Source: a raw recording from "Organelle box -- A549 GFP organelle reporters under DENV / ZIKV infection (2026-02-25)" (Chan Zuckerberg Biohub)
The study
Live A549 human lung adenocarcinoma cells, each well carrying one GFP-tagged organelle marker, were imaged in 3D every 6 h on a spinning-disk confocal in two uninfected wells, one Dengue-virus well and one Zika-virus well. The collection allows organelle markers to be compared across these conditions; nobody chose this field for what it shows, and it may be uneventful.

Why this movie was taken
It is one uninfected control field, well B3. Left panel: GFP-tagged NCLN, a marker for endoplasmic reticulum, as a maximum projection that may not span the cells' whole depth; it is reduced in size and shown at gamma 0.7 with fixed contrast, so the brightest parts can saturate. Right panel: label-free phase of the same field, one plane, reconstructed from brightfield. Scale 0.352 µm per pixel. Only 4 frames, at 0, 6, 12 and 18 h after the first frame; cells can move, divide or detach unseen between them. No virus was added to this well. There is no nuclear or infection channel, and no added correction for bleaching, drift or focus. Fields of one well may overlap and are not independent replicates.

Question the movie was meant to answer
In uninfected cells, what do the NCLN-GFP signal, cell shape and cell coverage look like over 18 h, and do they change?

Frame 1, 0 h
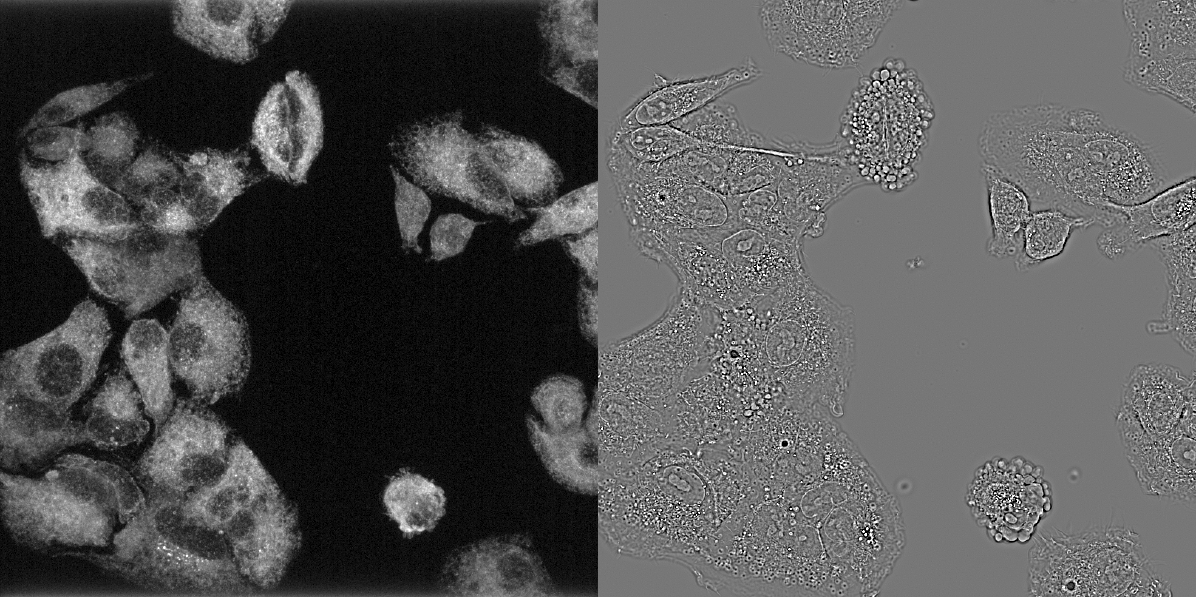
NCLN (nicalin) is an ER membrane protein. In other work it forms a complex with TMEM147 and NOMO beside the Sec61 translocon, where ribosomes feed multi-pass membrane proteins into the bilayer (PMC7505659). The GFP tag should therefore report the ER of these A549 cells, the membrane that dengue and Zika viruses remodel into replication sites. This uninfected well asks how much ER signal, shape and coverage vary without virus.

At the start, the cells form spread epithelial islands and a few small groups, with ample bare substrate left to grow into. NCLN-GFP fills the cytoplasm, is dimmer over the nuclei, and thins to a fine mesh at flat margins, as expected for ER. Its level differs between neighbours, probably through both expression and cell thickness.

One compact, heavily blebbed body beside the upper island is probably two cells pressed together, perhaps recent daughters. Two NCLN-poor zones, likely flattened nuclei, face each other across a thin ER-positive seam that runs nearly the body's whole 40 µm length, and phase shows a matching line, as a cell border would. The zones are about 30 µm long, too long for ordinary anaphase plates. A second round, blebbed, NCLN-bright cell lies alone; without a nuclear marker it could be dividing, dying or simply poorly attached. The two small adjacent angular cells may be recent daughters, but their birth was not seen.

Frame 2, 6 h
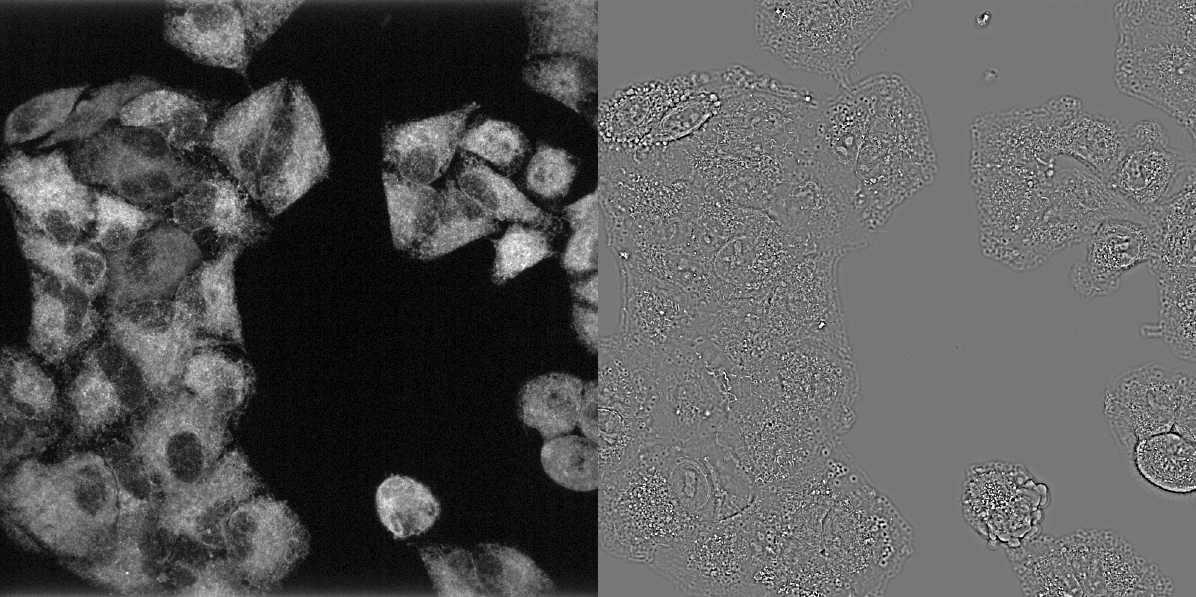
The island grows denser and wider, as healthy, uninfected A549 cells should when they have room. Cells fill its narrow waist, whose free margin has moved out by roughly 12-22 µm, and more cell bodies are packed there. Some earlier gaps between ER signals were already covered by thin, NCLN-poor cytoplasm, so part of the filling is thickening. The right-hand group also changes: two broad and two small angular cells have given way to a tight patch of about seven bodies, in which individuals cannot be matched. Division and inward migration probably both contribute, but 6 h gaps hide the individual events.

The blebbed pair has lost its large blebs and flattened, its elongated nuclei still facing each other across an ER-lined seam. This supports live cells spreading out. The outer body's NCLN-poor zone has two lobes, so that cell may hold two nuclei.

The isolated blebbed cell, if it is the same one, is still round; mitosis averages about 45 min in human and mouse lines (PMC5077699), so arrest, dying or a poorly attached interphase cell fits better. Blebbing alone does not show dying, because a previously smooth elongated cell on the left island is now blebbed too. Another smooth cell has rounded up in the lower right group, probably for mitosis.

NCLN-GFP still fills the cytoplasm, is dimmer over nuclei and outlines some nuclear envelopes, with persistent differences between neighbours, so the ER shows no obvious overall reorganisation.

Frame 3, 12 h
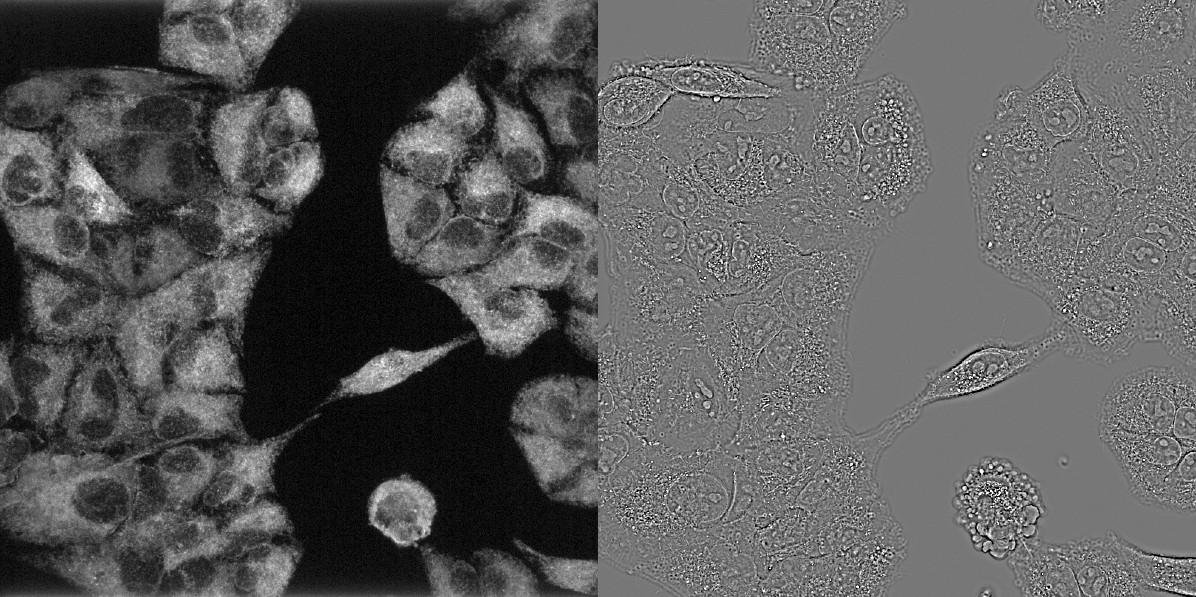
The uninfected cells keep adding to their sheet. The right-hand group has spread and merged with cells beside it, filling most of the gaps and flattening so that more nuclei show as NCLN-poor ovals. Division and migration probably both contribute. The smooth round cell in the lower right group is gone, and several flattened nuclei now sit in that cluster, consistent with a completed but unseen division. In the left island, a dim cell that had one large nucleus has given way to two narrow nuclei with NCLN-filled cytoplasm between them, which fits another unseen division, although an overlapping neighbour is possible.

A spindle-shaped cell now stretches between the two islands, its ER running into both tapering processes. It probably crawled out from an island edge and is held under tension by adhesions at both ends, though its origin is hidden in the gap.

At the pair on the upper island, the inner cell keeps its nucleus behind the old seam, but the outer cell's place now holds two nuclei with a new NCLN-poor cleft between their cytoplasms, across the line of the seam. A further division, late cleavage of a binucleate cell, or an arriving neighbour could explain three bodies.

The isolated cell stays round and blebbed, but it has not shrunk and keeps bright NCLN-GFP around a nucleus-like NCLN-poor centre. That weakens mitotic arrest and apoptosis and favours a poorly attached cell. Elsewhere the ER pattern is unchanged.

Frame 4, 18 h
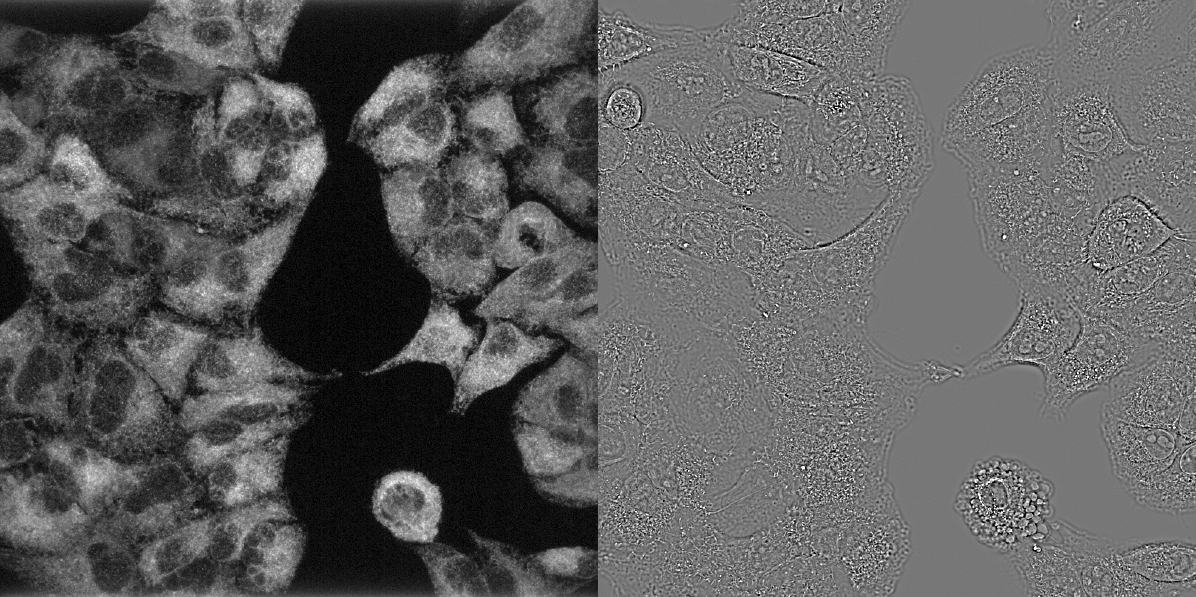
The uninfected cells are still active and the right-hand island closes in on the left. Its upper margin has advanced by about 14 µm at the narrowest point while the left margin moved only 1-3 µm, cutting the ER-free channel there from about 25 to 7 µm. The spindle cell has probably moved to the right-hand island, since a cell with a tapering tail now sits there. Its tail points at a process from the opposite island. ER thins out before the two tips meet, but phase shows a fine strand still linking them, so that contact is probably being stretched as the cell moves.

In the right-hand island, a cell has rounded up, with smooth ER around an irregular, NCLN-poor centre instead of an oval nucleus. This suggests chromosomes in prometaphase or metaphase, consistent with continued proliferation. On the left island, a small smooth cell about 12 µm across has rounded up where an elongated cell lay; it could be shrinking, detaching or dividing.

The isolated cell remains round, blebbed and NCLN-bright after 18 h, and its ER-filled body is slightly wider than before. A nucleus-like oval in its centre makes mitotic arrest less convincing. Poor adhesion fits better than apoptosis: in another field of this well, a similar blebbed cell was followed by a smooth round one and then a two-nucleus pair.

Across the sheet, NCLN-GFP keeps its cytoplasmic pattern, so growth and shape changes occur without obvious ER reorganisation.

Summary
These uninfected A549 cells build an epithelial sheet by growing, probably dividing, and crawling into bare substrate, and they keep a cytoplasm-wide ER throughout. NCLN-GFP reports that ER as a fine mesh that is dimmer over nuclei, outlines some nuclear envelopes and thins at flat margins.

At 0 h the cells form separate islands, and one blebbed body looks like two cells pressed together, with nuclei facing across an ER-lined seam. By 6 h that pair has flattened, the left island is denser, the right-hand group is a tight patch of about seven bodies, and another cell has rounded up. By 12 h that rounded cell is gone and its cluster holds several flattened nuclei, a cleft divides the outer member of the pair, the right-hand groups have merged, and a spindle-shaped cell spans the gap. At 18 h the right-hand island has narrowed the channel to about 7 µm, a fine strand links the islands, and another cell may be in mitosis. Division and migration probably both contribute, but no event was followed continuously. One isolated, blebbed cell stays round in every frame.

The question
The movie answers this largely for coverage and shape, and partly for ER level. The area with NCLN-GFP rises from about 46% of the field at 0 h to 55, 66 and 75% at 6, 12 and 18 h; phase, which includes thin ER-poor margins, gives about 53 to 78%. Two other uninfected fields also fill, from about 40% to 62-65%. Shape changes locally, as cells flatten, pack together, round up or elongate, without sheet-wide rounding or loss. The typical NCLN-GFP signal per covered area falls by only about 6%, against changes of about 2% in the other two uninfected fields, so the ER level is close to steady; thickness, bleaching and focus could explain so small a fall. Neighbours still differ in level, and large bright ER clumps stay rare. One Zika-well field gains such clumps at 12-18 h, but a single field cannot establish a virus effect.

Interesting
1. Blebbing here need not mean death. The pair loses its large blebs as it spreads, and the isolated cell keeps its NCLN-GFP while its ER-filled body widens from about 21 to 25 µm. In another field of this well, a blebbed cell was followed by a smooth round one and then a blebbed two-nucleus pair. In other work, rounded cells store excess surface in bleb-like protrusions (PMC4807848). Blebs reach about 5 µm beyond the ER, but flat margins also extend about 3.5 µm, so ER exclusion is not shown to be special to blebs. Confidence is moderate. Test with a viability dye, annexin V and an adhesion marker in fast, full-depth imaging.

2. The pair's site gains cell bodies by 12 h and holds several unevenly sized, rounded NCLN-poor compartments by 18 h. These could be crowded nuclei, vacuoles, or lobed nuclei and micronuclei after faulty division; the outer body may already have had two nuclei at 6 h. Confidence is low. Test with H2B and membrane markers every few minutes.

3. The strand between islands (12–18 h) may be a tension-bearing contact that guides closure, or simply a trailing tail. Confidence is low to moderate. Test with E-cadherin and actin imaging, then laser-cut the strand and measure recoil.

